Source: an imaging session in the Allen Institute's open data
# One picture, several answers: the upper layers of visual cortex in an impatient mouse

This mouse could not wait. It was supposed to lick only when a flashing picture changed, and every early lick postponed the change. It licked so often that one picture typically stayed for 36 flashes, and once for 191. A test of change detection thus became a long look at how visual cortex answers the same picture again and again.

The answer did not fade away, and it did not hold still. One group of neurons responded for several seconds. Then, from one flash to the next, a partly different group took over, although the picture was the same. These switches also set off a smaller version of the signal that marks a real change. The most likely cause is a movement of the eyes, which could not be checked here. If that is right, this cortex faces the problem of telling a new world from a new view of the old one.

## The circuit and the experiment

In primary visual cortex, input from the thalamus arrives mainly in layer 4 and passes up to layers 2 and 3, which send it on to other cortical areas. Above them lies layer 1, whose few neurons are inhibitory. Each visual neuron responds to a small part of the retina, so its answer depends on both the picture and the direction of gaze.

The recording followed 1,522 neurons for 75 minutes in one 20-week-old male mouse. They lay in a column 400 µm wide, at eight depths from 40 to 310 µm, spanning layer 1 to roughly the top of layer 4. Excitatory and inhibitory neurons alike made a calcium indicator, jGCaMP8s, concentrated in the cell body. The two classes cannot be told apart here, but most cells below layer 1 should be excitatory. Each was sampled about 9.5 times a second. Stray screen light and the glow of surrounding tissue have been subtracted from the responses.

The mouse was head-fixed on a running disc and at a late stage of training. For an hour, one of eight natural pictures appeared for a quarter of a second every three quarters of a second, with grey in between. Five minutes of grey came before and after, followed by ten showings of a 30-second film.

The mouse began a bout of licking about every 2.7 seconds and spoiled 1,010 of 1,137 trials by licking early. It still knew the task. It caught 81 of 107 changes (76%), whereas it licked at 36% of repeats that came after a similar wait, and at 8 of the 15 that the task scored as sham changes.

## The response to an unchanging picture jumps between patterns

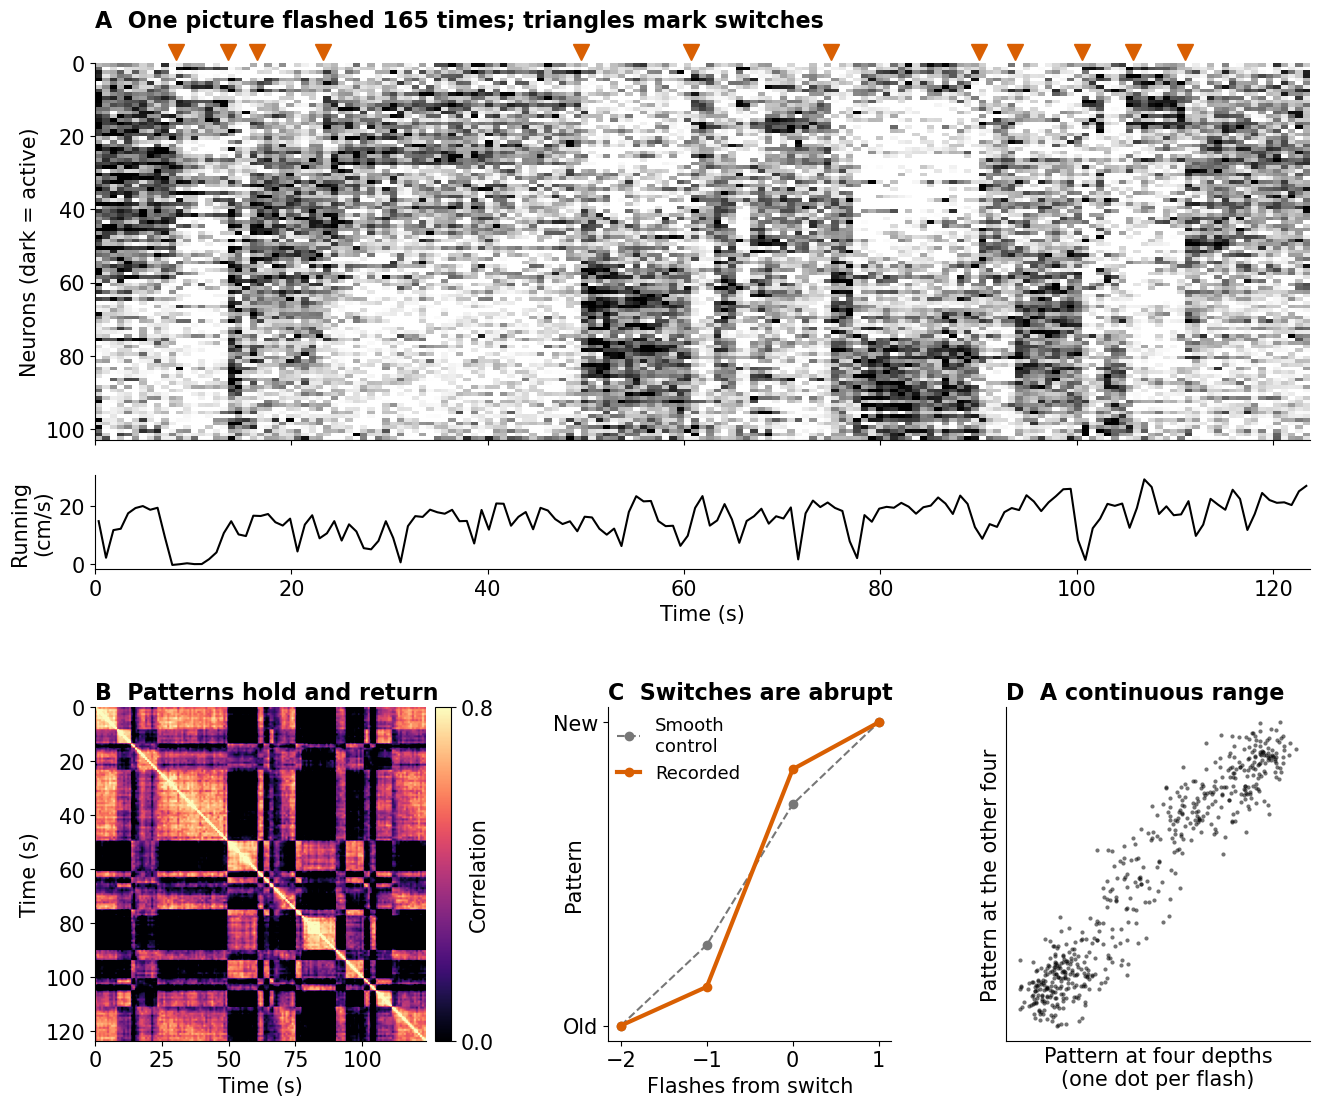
Panel A shows the 103 neurons that one picture drove most strongly, over two minutes in which only that picture appeared. Groups of cells turn on and off together. Panel B compares every flash of that stretch with every other: bright squares on the diagonal are periods with a stable pattern, and bright patches away from it are returns to an earlier one.

The population made 203 such switches in 49 minutes of repeats, about four a minute, and made them for all eight pictures. Successive switches were typically 7 seconds apart, although one pattern lasted 55 seconds. The count depends on where the line is drawn; a stricter criterion leaves 127.

Switches involved the whole column. When the neurons at four of the depths switched, those at the other four switched on the very same flash 77% of the time, against 5% if the depths were independent. In that second set of cells, the patterns before and after a switch correlated at 0.34. The figure was 0.65 in stable periods and 0.08 across a real change of picture. A switch therefore took the population about halfway to the dissimilarity of a different picture.

The change was abrupt (panel C). Of the distance covered over the four flashes around a switch, 73% came in a single step. Artificial data that wandered smoothly by the same overall amount also produced apparent switches, about 130 of them, but these covered only 46% in that step. By the stricter criterion, the real population switched about three times as often as the artificial one.

Patterns came back. A stable pattern's best match from at least five minutes away correlated with it at 0.71, in cells not used to find the match, against 0.44 for an arbitrary distant pattern evoked by the same picture. They formed a continuous range rather than a few fixed states. Panel D places each repeat of one picture along the main direction in which its pattern varied, and the two sets of depths agree on the intermediate positions as well as the extremes. Across pictures, 27% of flashes fell in the middle third of the range, where the population could stay for up to 14 seconds.

Through all of this the picture remained recognisable: the population's response to a single flash identified it correctly 99% of the time, in stretches not used to learn the code.

## Neurons vary in teams, and the teams depend on the picture

Much of what looks like noise in a single neuron was shared. For strongly driven cells, neurons at other depths predicted 47% of the flash-to-flash variance in the response to a given picture. A single common rise and fall predicted only 12%, and running and licking 6%.

Some cells rose as others fell. Pairs driven by the same picture had an average correlation of only 0.07, but the values spread from about −0.25 to 0.40. Partners were intermingled, and close neighbours were scarcely more alike than cells over 200 µm apart. Partnerships also changed with the picture. The set of pairwise correlations was reproducible between separate showings of one picture (0.77) and much less so between pictures (0.33).

Running mattered, but it does not explain the switches. It made the average response to a repeat two to three times larger, and it raised activity in 25% of neurons while lowering it in 15 to 20%. A marked change of speed accompanied 48% of switches, against 27% of moments in general. Yet 40 switches occurred during steady running, and they were nearly as deep as the rest.

Movement of the brain under the microscope is a poor explanation too. It should disturb cells whatever they prefer, and between responses as well as during them. The jumps were instead concentrated in cells driven by the current picture and in the moments when they responded. The focus drifted by less than 3 µm over the session.

The best guess is gaze. A quick eye movement would place a different part of the picture on each cell's receptive field, all at once and at every depth. The pattern would hold while the eye held, return when the eye returned, and take intermediate forms at intermediate eye positions. In other work, head-fixed mice made such movements about four times a minute, averaging nearly 7 degrees (King and colleagues, eNeuro, 2023). The matching rate is suggestive, though the rate here depends on the criterion. The alternative is that the cortex shifts between competing groups of cells by its own dynamics. Without eye position, this session cannot decide between them.

## Adaptation takes one flash, and a switch partly undoes it

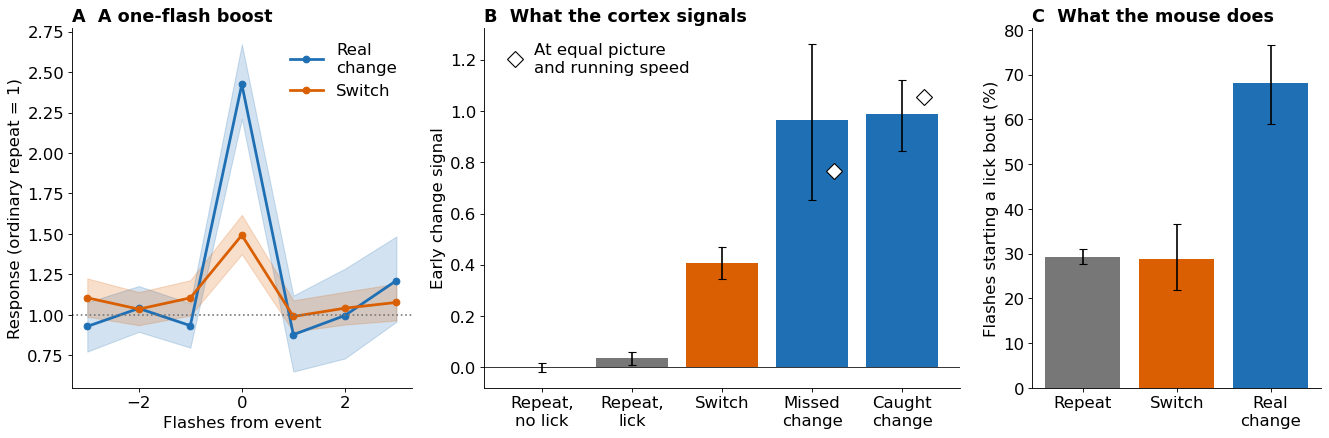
A new picture evoked 2.4 times the response of the same picture repeated at a similar running speed (panel A; bands and bars show 95% intervals). Nearly all of this advantage was gone by the next flash. That was so even after missed changes, when no reward intervened and the next response fell to 1.3 times the ordinary level.

Further repetition did little. In 31 long stretches, responses after the 45th flash were still 88% of those around the 9th to 20th. Nor did a longer run of repeats make the eventual change response larger. The circuit behaved as though it mainly remembered the most recent flashes.

A switch produced the same shape in miniature. The first flash of a new pattern evoked 1.5 times the ordinary response, and the next was back to normal. The boost was as large during steady running. Cells with larger boosts at real changes tended to have larger ones at switches (correlation 0.42).

Short-term depression of synapses would explain both. Recently used inputs are weakened, so anything that brings fresh inputs into play gets one strong response. A model built on this principle reproduces adaptation and behaviour in this task (Hu and colleagues, PLoS Computational Biology, 2021). Such a mechanism cannot know whether the picture changed or the eye moved. Eye movements also send a non-visual signal to this cortex through the thalamus (Miura and Scanziani, Nature, 2022), which could add to the boost.

## The mouse's mistakes are mostly invisible in this column

A mouse that licks at the wrong time might be seeing changes that are not there. This column gave almost no sign of that. Its activity about 100 to 200 ms after a flash, ahead of the typical lick at 330 ms, distinguished changes from repeats well. Panel B puts this early signal on a scale where an ordinary repeat is 0 and a change is 1. Before some 900 mistaken licks at repeats, it averaged 0.03.

The column also signalled the changes that the mouse missed. The signal averaged 0.96 on the 26 missed changes and 0.99 on the 81 caught ones. But most misses fell on two pictures that gave above-average signals and were caught on only 4 of 13 and 8 of 14 occasions. At equal picture and running speed, misses scored 0.77 and caught changes 1.05 (diamonds in panel B). The signal may therefore be about a quarter weaker before a miss, a gap at the limit of what so few misses can show.

Switches scored 0.41, and the mouse seemed to ignore them (panel C). When not already licking, it began at about 30% of switches and of ordinary repeats alike, against 68% of real changes. Even the switches with the largest signals drew no consistent excess of licks.

The probable reading is that this mouse's impatience arises downstream, in circuits that decide when to act. The column also sees only a small part of the screen, and the mouse may have relied on other parts.

## Responses to repeats fade most near the surface

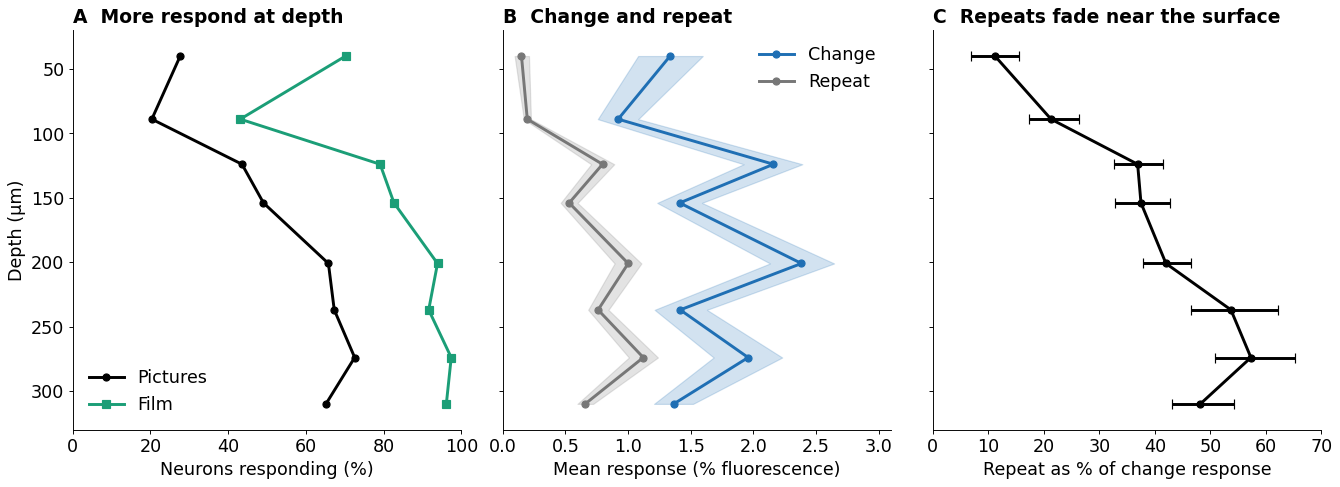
Overall, 53% of neurons were reliably excited by at least one repeated picture. The share rose from 20% at 89 µm to between 65% and 73% at 201 µm and below (panel A). Dim cells exaggerate this rise, since about 40% of the brightest third at 89 µm responded. A similar rise with depth is known for responses to gratings (O'Herron and colleagues, eNeuro, 2020). Strong responses were selective: of 338 strongly driven neurons, 72% responded that strongly to just one picture.

How much of the response survived repetition also varied with depth. Changes evoked a clear response at every depth, but the average response to repeats nearly vanished in the top two planes (panel B). Repeats kept about half of the change response at 237 to 310 µm, about 40% at 124 to 201 µm and 21% at 89 µm (panel C). They kept roughly 11% in layer 1, where five cells supplied about half of the change response.

These averages mix excited and suppressed cells, which may exaggerate the extremes. Among well-driven cells alone the gradient was shallower but still present: after about ten repeats, 39% of the response remained at 89 µm and 65% at 274 µm. It also held among cells of similar signal quality, and whether or not the surrounding glow was subtracted.

The shallow cells thus give more weight to what is new, though they still report what is on the screen: those at 89 µm alone identified a repeated picture 82% of the time. A plausible cause of the gradient is that depression accumulates with each synapse on the way up from the thalamus. A higher firing threshold in shallow cells would have the same effect.

Response order followed depth only weakly. The calcium signals of strongly driven cells reached half their peak at a median of 102 ms, with most between 62 and 175 ms. Cells at 124 to 154 µm trailed deeper ones by only 10 to 20 ms. Each cell's timing was highly repeatable for one picture (rank correlation 0.92) and partly preserved across pictures (0.5 to 0.6). Early and late cells lived side by side, which suggests that a cell's own inputs set its timing more than its depth does.

## The flashes hold down a population that prefers grey

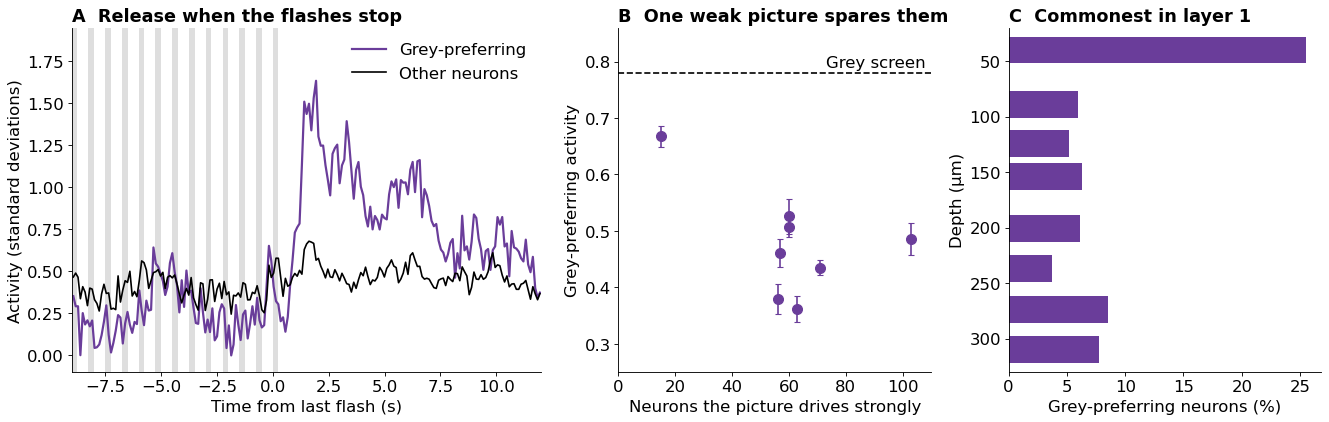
A set of 101 neurons, 7% of the total, was clearly more active on the opening grey screen than during the task, comparing only periods of running. An hour later, on the closing grey screen, 88% of them leaned the same way, against half of the other cells. They made up 12 of the 47 cells in layer 1 (26%), against 6% of deeper cells (panel C).

During the task their activity reached its lowest point about 200 ms after each picture disappeared, then climbed until the next one arrived. When the flashes ended, the climb continued through the time of the missing flash and peaked 1.4 to 1.9 seconds after the last picture (panel A). The peak coincided with a brief burst of running, which also raises these cells' activity. For 20 seconds the column as a whole was more active than in any 20 seconds of the task, although after that burst the mouse mostly stood still. The task ended only once, so surprise or arousal may have contributed.

One picture provided a natural test of what holds these cells down. It strongly drove just 15 neurons in the column, whereas the others each drove 56 to 103. While it was showing, the grey-preferring cells recovered 59% of the way to their level on the closing grey screen (panel B), though the rhythm and the rules were unchanged. This points to inhibition recruited by visual drive, more than to engagement in the task. Among the other seven pictures, however, stronger drive did not mean deeper suppression.

Inhibitory cells that make the peptide VIP are known to be suppressed by familiar pictures and to ramp up when a flash is omitted (Garrett and colleagues, eLife, 2020). Electrical recordings likewise show ramps running uninterrupted through an omission (Nitzan and Buzsáki, Science Advances, 2025). Some of these cells may be VIP cells, and those in layer 1 are presumably inhibitory, but their identity is a guess. Their climb could be simple recovery from inhibition and need not be a prediction.

## Few cells seem to ignore everything, and most of those are shallow and dim

Eight pictures are a narrow test. Of the 612 neurons with no detectable response to them, 68% followed the film, though often weakly. That left 195 cells, 13% of the total, with no detectable response to either. They made up half of the cells at 89 µm and only 2% of those at 274 to 310 µm. They showed little activity of any kind, with a median of 8 large calcium transients in the whole session, against 142 in other cells.

Some of this quiet is probably a failure to see. Cells at 89 µm stood out from their surroundings less than half as brightly as deeper cells did. Three quarters of the dimmest third at that depth seemed unresponsive, against 27% of the brightest third. Yet among equally bright cells at 201 µm and below, the share was 3% or less. The top of layer 2 therefore does seem to hold more neurons that fire rarely, perhaps because they need a very particular stimulus. Their true share is uncertain, since dim cells can hide responses and entirely silent cells may never have been detected.

## What this session adds

In this one column of one mouse, the average response to a picture blended a continuous range of recurring patterns, among which the population jumped every few seconds. A new pattern earned one enlarged response, as a new picture did, and the preference for a change of picture grew toward the cortical surface. Fast adaptation is well established. That the switches come from the eyes is the main conjecture, and it makes a direct prediction: a record of gaze should show a jump at most switches, and the same eye position whenever a pattern returns.

